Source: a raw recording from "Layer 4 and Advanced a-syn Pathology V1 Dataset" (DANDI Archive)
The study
Alpha-synuclein preformed fibrils, which seed Lewy-like aggregates, were injected into mouse primary visual cortex (V1), and neuronal calcium was imaged there in vivo. The collection follows layer 4 activity at 3-6 months after injection and, in Thy1-jRGECO1a mice, activity at an advanced stage (11-13 months).

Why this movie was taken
It is one of many recordings, not chosen for what it shows. Live Thy1-jRGECO1a mouse 1222 was imaged by two-photon in V1, 13 months after injection; whether it received fibrils or was a control is not stated. The run is labelled DG, read as drifting gratings; stimulus times are not stored. jRGECO1a, a red calcium indicator in excitatory neurons, brightens when they fire; it does not label aggregates. Left: fluorescence, fixed contrast. Right: dF/F of the same field against each pixel's 30th percentile in this clip, 0% (black) to +58% (white); fine speckle is noise, embossed edges are tissue motion. The clip covers 0-59.6 s (150 frames, 0.4 s apart), from raw frames 77-676 of 1500 at 10 Hz, four averaged per frame, rigidly aligned and smoothed in time and space. Bleaching was not corrected. Scale not recorded.

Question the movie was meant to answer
Does fluorescence in V1 change during the visual stimulation run, where and when, and are changes confined to individual cells or shared across the field?

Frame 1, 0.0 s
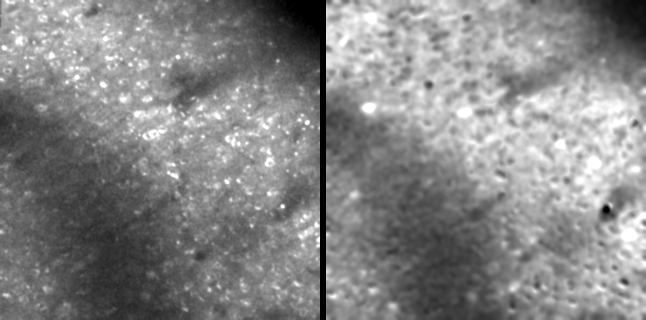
The excitatory neurons here, with cell bodies set in a felt of dendrites and axons (neuropil), make up part of the V1 circuit that turns visual input into spikes. Spiking opens voltage-gated calcium channels, and jRGECO1a brightens as calcium enters, then fades as the cell clears it; in other Thy1-jRGECO1a mice the somatic signal in V1 halves within 0.11-0.18 s after a grating response [PMC6181368]. Many labelled somata appear as rings because the indicator carries a nuclear export signal. The compact bright puncta could be indicator trapped in lysosomes, as reported in these mouse lines [PMC6181368], small processes or lipofuscin in this aged brain. The dark bands are probably shadows of overlying blood vessels. Drifting gratings normally recruit sparse sets of orientation-tuned cells and also drive the neuropil [PMC5519560], while running or arousal can lift the whole network; fibril-seeded pathology could alter any of these, but this animal's treatment is unknown.

The clip opens with dF/F well above baseline across most of the neuropil and more than a dozen soma-sized spots standing out above it. That fits a shared rise in population activity with some strongly firing neurons on top. The weaker rise in the shadowed regions says little, because dim tissue is damped in this measure. Uncorrected bleaching or a focus shift could also lift the first frame, and the dark pits beside some cells suggest tissue displacement. Whether the rise falls within seconds or drifts down slowly will help separate these.

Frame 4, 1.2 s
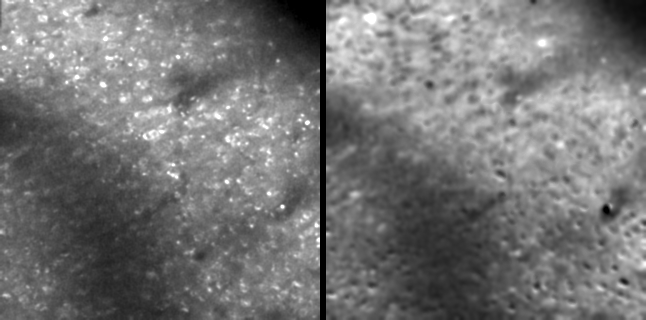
The shared network activity is subsiding. Raw fluorescence drops about 6% across the field between 0.4 and 1.2 s, much faster than steady bleaching would take it. The fall is deeper in the lower and central tissue (about 7%) than in the upper, densely labelled part (3-4%). It also outlasts the indicator's own fast decay, so it probably tracks firing that tails off over about a second, though averaging of neighbouring frames blurs the exact rate. The displacement pits keep their shape while the surrounding haze dims, so motion or refocusing is a poor explanation for most of it. A shared drive, such as an ending stimulus response or a dip in arousal, probably weakened; these frames cannot tell them apart.

Individual neurons do not simply follow this decline. Most of the strongly lit somata from the opening fade, some within 0.4 s and others more slowly. Meanwhile other cells reach their peak at 0.4-0.8 s, most clearly one near the corner of the densely labelled region and one beside the large vessel shadow, and then dim. A further cell near the dark edge brightens only by 1.2 s. Their staggered timing suggests separate spike bursts on top of the common signal.

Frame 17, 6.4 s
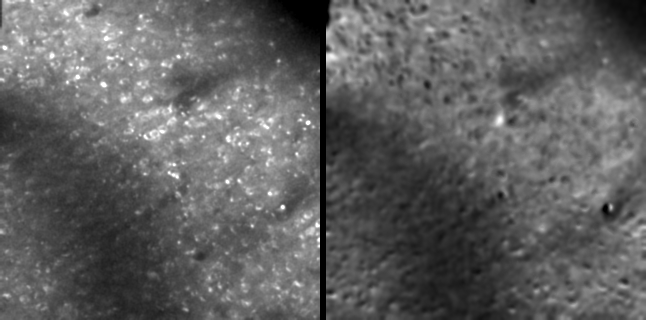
The shared activity dips, surges again and falls back. Mean fluorescence drops until 3.2 s, then climbs about 4% to a new peak at 5.2-5.6 s, spread over the labelled tissue and the large vessel shadow alike, and by 6.4 s has lost about 5%. The tissue position barely shifts while this happens and bleaching cannot produce a rise, so a second burst of shared network drive about 5 s after the opening one is the likely cause; a grating or a brief arousal could supply it.

Against this, individual neurons fire in turn. The cell near the dark edge brightens further to peak around 2.0-2.4 s, is still bright at 2.8 s and has nearly faded by 4.0 s, suggesting a sustained burst of spikes rather than a single one. Another in the densely labelled region appears at 4.8 s and is gone by 5.6 s. A cell in the lower tissue peaks with the surge at 5.2 s, and one at the tissue's side margin at 5.6-6.0 s. A cell just below the vessel shadow lights up at 6.0-6.4 s, when the shared signal is already falling. Their immediate neighbours stay dim, so these look like cell-specific events. Stimulus tuning or spontaneous firing could produce that sequence.

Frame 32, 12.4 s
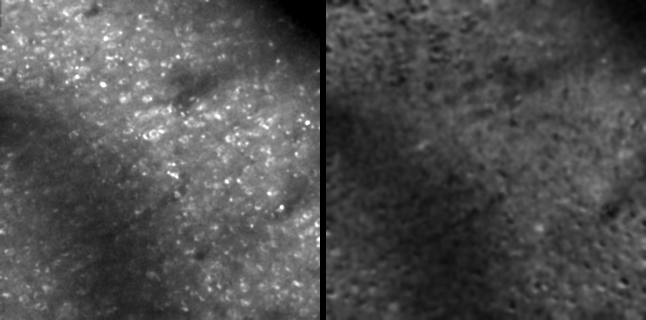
The population signal sinks further, with small shared lifts on the way. Mean fluorescence rises about 2% around 7.6-8.0 s and again at 10.8 s, each followed by a fall, and by 12.4 s sits about 6% lower than at 6.4 s. Each lift is brief enough for a burst of shared firing. The slow descent under them lasts many seconds, far longer than the indicator takes to report cleared calcium, and takes in both the densely labelled region and the shadowed bands, so bleaching or focus drift is at least as likely as waning network drive. Tissue position changed too: the displacement doublet at the bright punctum near the lower vessel shadow weakens and nearly vanishes by 12.4 s.

Individual neurons remain sparsely active. The cell below the vessel shadow is dark by 7.2 s and flickers weakly once more at 8.0 s. At 7.6 s separate cells light up in the densely labelled region and below the large shadow, and at 9.2 s the cell at the side margin fires again, more strongly than at 5.6 s. A spot in the far corner of the densely labelled region appears at 10.4 s and is gone by 11.2 s, a cell near the dark corner peaks at 10.8 s, and a softer, cell-sized one emerges beside the large shadow at 12.0-12.4 s. None recruits its neighbours.

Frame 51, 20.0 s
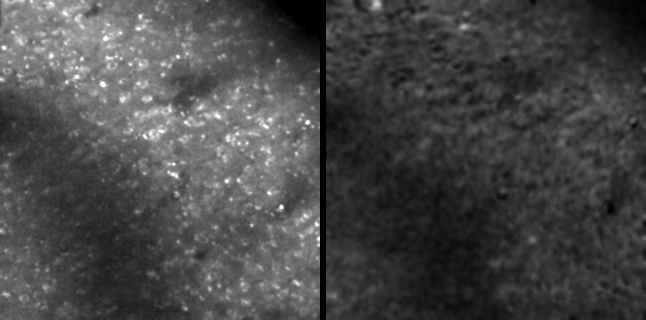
The shared signal pulses more than once while its floor keeps dropping. A lift near 13.6 s is slight (about 1%) and coincides with stronger displacement doublets, so tissue shift may explain part of it. Clearer rises follow at 17.2 s (nearly 3%) and at 20.0 s (about 2%), after the lowest point so far at 19.2 s. The tissue moves a fraction of a cell width during these two as well, but the large vessel shadow brightens with the labelled tissue, as a shared neuropil response would make it do. The slow loss beneath these pulses is better explained by bleaching or focus drift than by a network falling silent.

Individual neurons keep firing sparsely and in changing combinations. A cell beside the lower small vessel shadow brightens at 16.0 s and is dark by 17.6 s, when two others, one bordering the large shadow and one deeper in the labelled tissue, are lit together with the shared rise. At 18.8 s a neighbouring pair near the dark corner lights up and is gone by 20.0 s, while another near the tissue's upper margin persists. These look like separate spike bursts; whether gratings evoke them cannot be told from a single pass. The spot at the very edge at 20.0 s is rimmed by dark pits, so motion may contribute.

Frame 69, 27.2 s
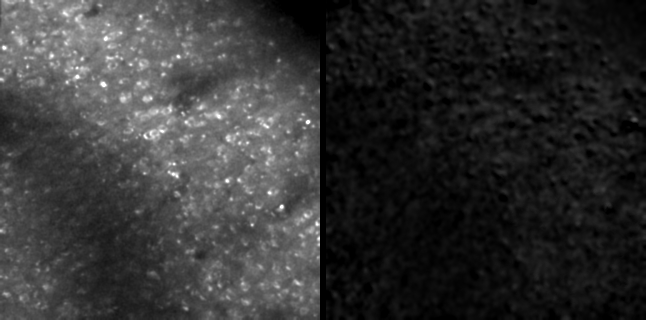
The population's floor keeps sinking, with one clear shared lift. Mean fluorescence dims from 20.0 to 23.6 s, rises nearly 3% to 24.8 s across labelled tissue and shadow, then falls through 26.0 s to its lowest point so far at 27.2 s. The shared peaks at 5.2, 8.0, 17.2, 20.0 and 24.8 s lie close to multiples of 4 s apart, a regularity that a repeated stimulus would produce and spontaneous activity would not be expected to. The slow descent to near baseline does not mean the network has gone quiet, because a steady loss by bleaching, strongest early, would bring the tissue there too. Stronger displacement edges at 27.2 s mean a tissue shift could contribute to the last drop.

Few individual neurons are active. The bright spots at the tissue's upper margin are gone by 21.2 s. A soma-sized spot in the labelled tissue is lit at 20.4 s, and another near the tissue's side margin at 24.0-24.4 s, just before the shared lift. The bright speck near the edge at 27.2 s sits beside a dark pit, so it is more likely motion than spiking. Resting cells still show as rings, so the indicator remains present and the labelled cells have not been lost.

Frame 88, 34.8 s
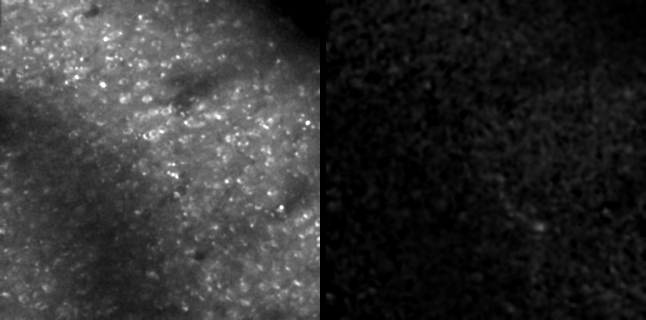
The population responds as a whole once more: between 27.2 and 28.4 s mean fluorescence rises about 4% across the labelled tissue, strongest in its upper part and weaker in the large vessel shadow, then drops back by 29.6-31.2 s. Bleaching cannot produce a rise, and although the lower tissue shows displacement doublets, the upper tissue brightens smoothly, so motion is unlikely to explain it all. A smaller lift follows at 32.8 s (nearly 3%). Both continue the spacing of about 4 s seen at 20.0 and 24.8 s. This is probably the beat of repeated gratings, since in other work moving gratings drive V1 neuropil strongly and more reliably than single cells [PMC5519560]. The 28.4 s lift is similar in size to the one at 5.2 s.

A few neurons join the 28.4 s rise: one near the dark corner, the same cell that fired at 10.8 s, and, more weakly, two adjacent cells near the tissue edge, one ring-shaped as expected for nucleus-excluded indicator. All have faded by 29.6 s.

At 34.8 s one soma-sized spot lights up beside the large shadow, where a softer spot glowed at 12.4 s, so one neuron has probably fired twice. The faint line leading to it also shows at 32.4 s without the spot, so it may be a process or a vessel edge shifting.

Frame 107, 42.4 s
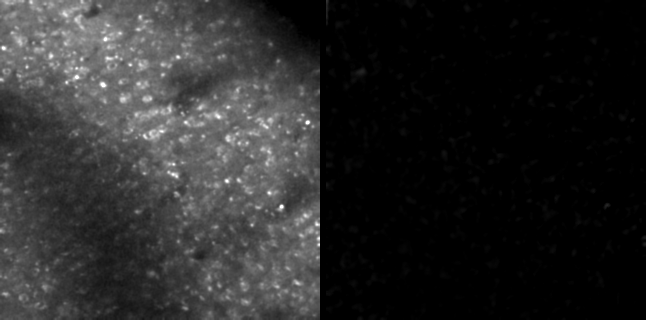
The shared pulses continue, though weaker and on a sinking floor. Mean fluorescence creeps up by about 1.5% to 36.0 s across the labelled tissue and shadow, drops by 37.2 s to its lowest so far, and sinks further to 39.2 s, before rising about 2.5% to 40.8-41.2 s. Both rises fall on the 4 s spacing of the earlier lifts, as repeated gratings would predict, but the second is streaked like displaced tissue, and it coincides with a shift of the field, so it is weaker evidence. By 42.4 s the tissue is almost entirely at or below baseline; slow bleaching or focus drift brings it there as readily as falling drive does.

Few neurons are visibly active. The soma-sized spot from 34.8 s has gone by 36.0 s, while a cell near the tissue edge, the one that fired at 24.0 s, brightens gradually from about 35 s to 36.4 s and is dark by 37.2 s, suggesting a longer run of spikes. A faint spot in the densely labelled region at 42.0-42.4 s might be another weakly active cell. The recurring glint at the bright punctum sits beside a dark pit at 36.0 s, so movement explains it better than calcium.

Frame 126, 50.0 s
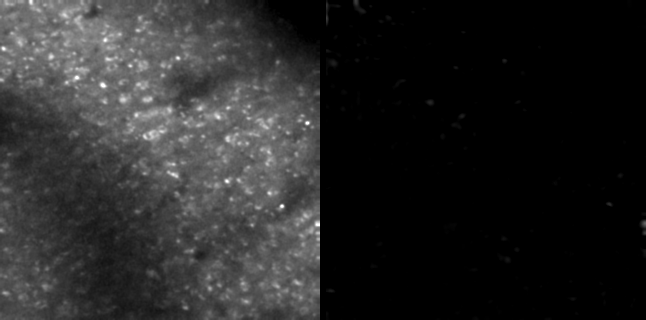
The tissue stays near or below baseline to 47.2 s, lowest at 46.4 s, and then brightens together. Mean fluorescence climbs about 5% between 46.4 and 48.8 s and is lost again by 50.0 s, a swing at least as large as the 28.4 s one, and on the same 4 s spacing. It reaches well into the large vessel shadow, as shared neuropil drive from a grating would. Its mottled texture and the lack of clearly recruited somata show that tissue movement contributes as well, so how much is firing cannot be fixed. A weak lift of about 1% at 44.4 s also fits the rhythm.

At 43.2-43.6 s a single soma-sized spot lights up weakly in the labelled tissue beyond the large vessel shadow. It is gone by 44.8 s and its neighbours stay dark, consistent with one neuron's brief spike burst.

By 50.0 s the ring-shaped cells smear and lose their dark centres, showing that the tissue has moved or shifted focus. The animal probably moved, which can also raise cortical arousal, but the scattered spots at 50.0 s, including the one at the tissue edge, cannot safely be read as spiking.

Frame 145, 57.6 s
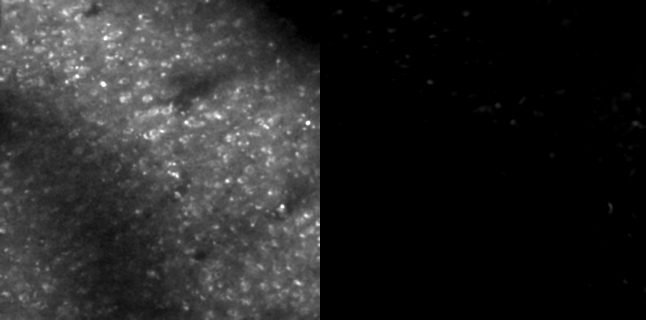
A few neurons fire and the field lifts with some of them. At 50.4-50.8 s two soma-sized spots light up on either side of the large vessel shadow, while the tissue is still blurred; their isolation and round shape make spiking more likely than motion. At 52.0-53.2 s the first of these cells fires again, together with two others in the lower tissue, one below the bright punctum that also shows as a cell glowing in the raw fluorescence. Mean fluorescence rises about 3% to 52.4 s, most in the lower tissue on both sides of the shadow, and falls about 6% by 54.0 s. This lift comes 4 s after the one at 48.8 s, so a grating response is the likely cause, with movement or a focus shift possibly adding to its mottled look. All three cells have nearly faded by 53.6 s.

The mean rises again by nearly 3% from 54.0 to 56.0 s, although from 53.6 to 56.4 s almost no tissue exceeds the clip baseline: slow bleaching or drift has lowered the floor so far that weak responses stay hidden beneath it. At 57.6 s small, weak spots appear in the upper tissue while the lower tissue stays dark. The tissue is shifted at that moment, so these spots are poor evidence for coordinated firing.

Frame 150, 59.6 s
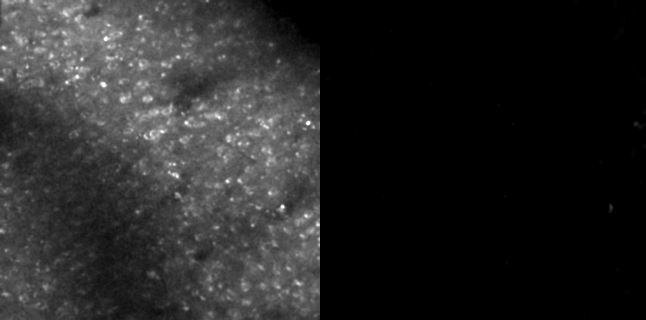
The network ends the clip with one neuron firing. A soft, soma-sized spot below the large vessel shadow appears at 58.8 s, is slightly brighter at 59.2 s and is nearly gone by 59.6 s, while its neighbours stay dark. The same spot lit up at 7.6 s and at 50.4 s, so this is a cell that fires repeatedly, and not one of those seen at 16.0 and 43.6 s, which lie elsewhere. The small spots in the upper tissue persist to 58.0 s and fade together by 58.8 s without growing into a population response. The sliver beside the bright punctum remains, as expected for displaced tissue.

Across the clip, V1 shows both kinds of change: sparse single-cell events, and shared neuropil lifts of about 1-5% that tend to return every 4 s, most clearly at 5.2, 17.2, 24.8, 28.4, 48.8 and 52.4 s. Other grating runs in this dataset show the same 4 s beat, at nearly the same delay from the start of recording, and two spontaneous runs show no reliable one, so the shared lifts are probably grating responses even though the stimulus times are not stored. The slow decline beneath them is probably mostly bleaching or settling at the start of imaging.

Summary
In mouse V1, excitatory neurons take in calcium when they spike, and jRGECO1a reports it in somata and in the surrounding neuropil. The clip opens with high neuropil signal and more than a dozen lit somata, and the shared signal falls about 6% between 0.4 and 1.2 s. After that, brief field-wide lifts of about 1-5% keep returning, with clear peaks at 5.2, 17.2, 20.0, 24.8, 28.4, 32.8, 48.8 and 52.4 s and weaker ones between. They tend to recur every 4 s. Beneath them fluorescence sinks by about a third over the minute, by nearly the same fraction in labelled tissue and vessel shadow (34-37%). Individual cells brighten for about 0.4-2 s at staggered times, for example near 2.4, 4.8, 9.2, 17.6, 34.8 and 50.8 s, probably from spike bursts, and several fire more than once.

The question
Largely answered. Fluorescence changes at two scales. Shared lifts span the neuropil, including the large vessel shadow, with the 4 s rhythm strongest overall. The rhythm is modest in this clip alone (about 1% amplitude, p = 0.03), but three other grating clips carry it too, and in all four it peaks 0.6-1.0 s after multiples of 4 s of recording time; two spontaneous clips show no significant rhythm. A repeated visual stimulus is therefore the likely cause, although its orientation and exact onset remain unknown. Cell-confined changes appear when single somata brighten while neighbours stay dark. The slow loss is probably mostly bleaching or settling at the start of imaging: a spontaneous clip of this mouse, also from the first seconds of a run, loses 29%, whereas a later stretch of another grating run loses 4%. Tissue movement confounds some lifts, especially at 48.8 s. Treatment effects cannot be judged.

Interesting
1. Different neurons light up at different times, usually without their neighbours, and some return: one cell fires at 7.6, 50.4 and 59.2 s, another at 12.4 and 34.8 s, another at 10.8 and 28.4 s. This could reflect the intermixed orientation preferences known in rodent V1 [PMC4974656], or spontaneous firing. I am fairly confident the events are sparse, but not of their cause. Cell traces aligned to the 4 s cycle over the whole run would test tuning.

2. The shared lifts involve the neuropil more than the somata. In other work V1 neuropil responds to moving gratings more reliably than nearby cells do [PMC5519560], which fits. Their size varies from cycle to cycle, perhaps with orientation or arousal. I have moderate to high confidence that they follow the stimulus, and moderate confidence that they are neural. Light from the screen reaching the detector could add to them, but the rise in raw units is more than twice as large in the brightest tissue as in the darkest. A run with the screen on and the laser off, and pupil and running records, would help.

3. The shadowed band does not respond less. Its weaker dF/F in the display comes at least partly from the damping of dim pixels; in the raw signal its 4 s modulation is proportionally as large as in the labelled tissue or larger (about 1.4% against 0.7-1.2%). Out-of-focus neuropil or an error in the estimated dark level could explain the excess. Measuring the detector offset would settle it.

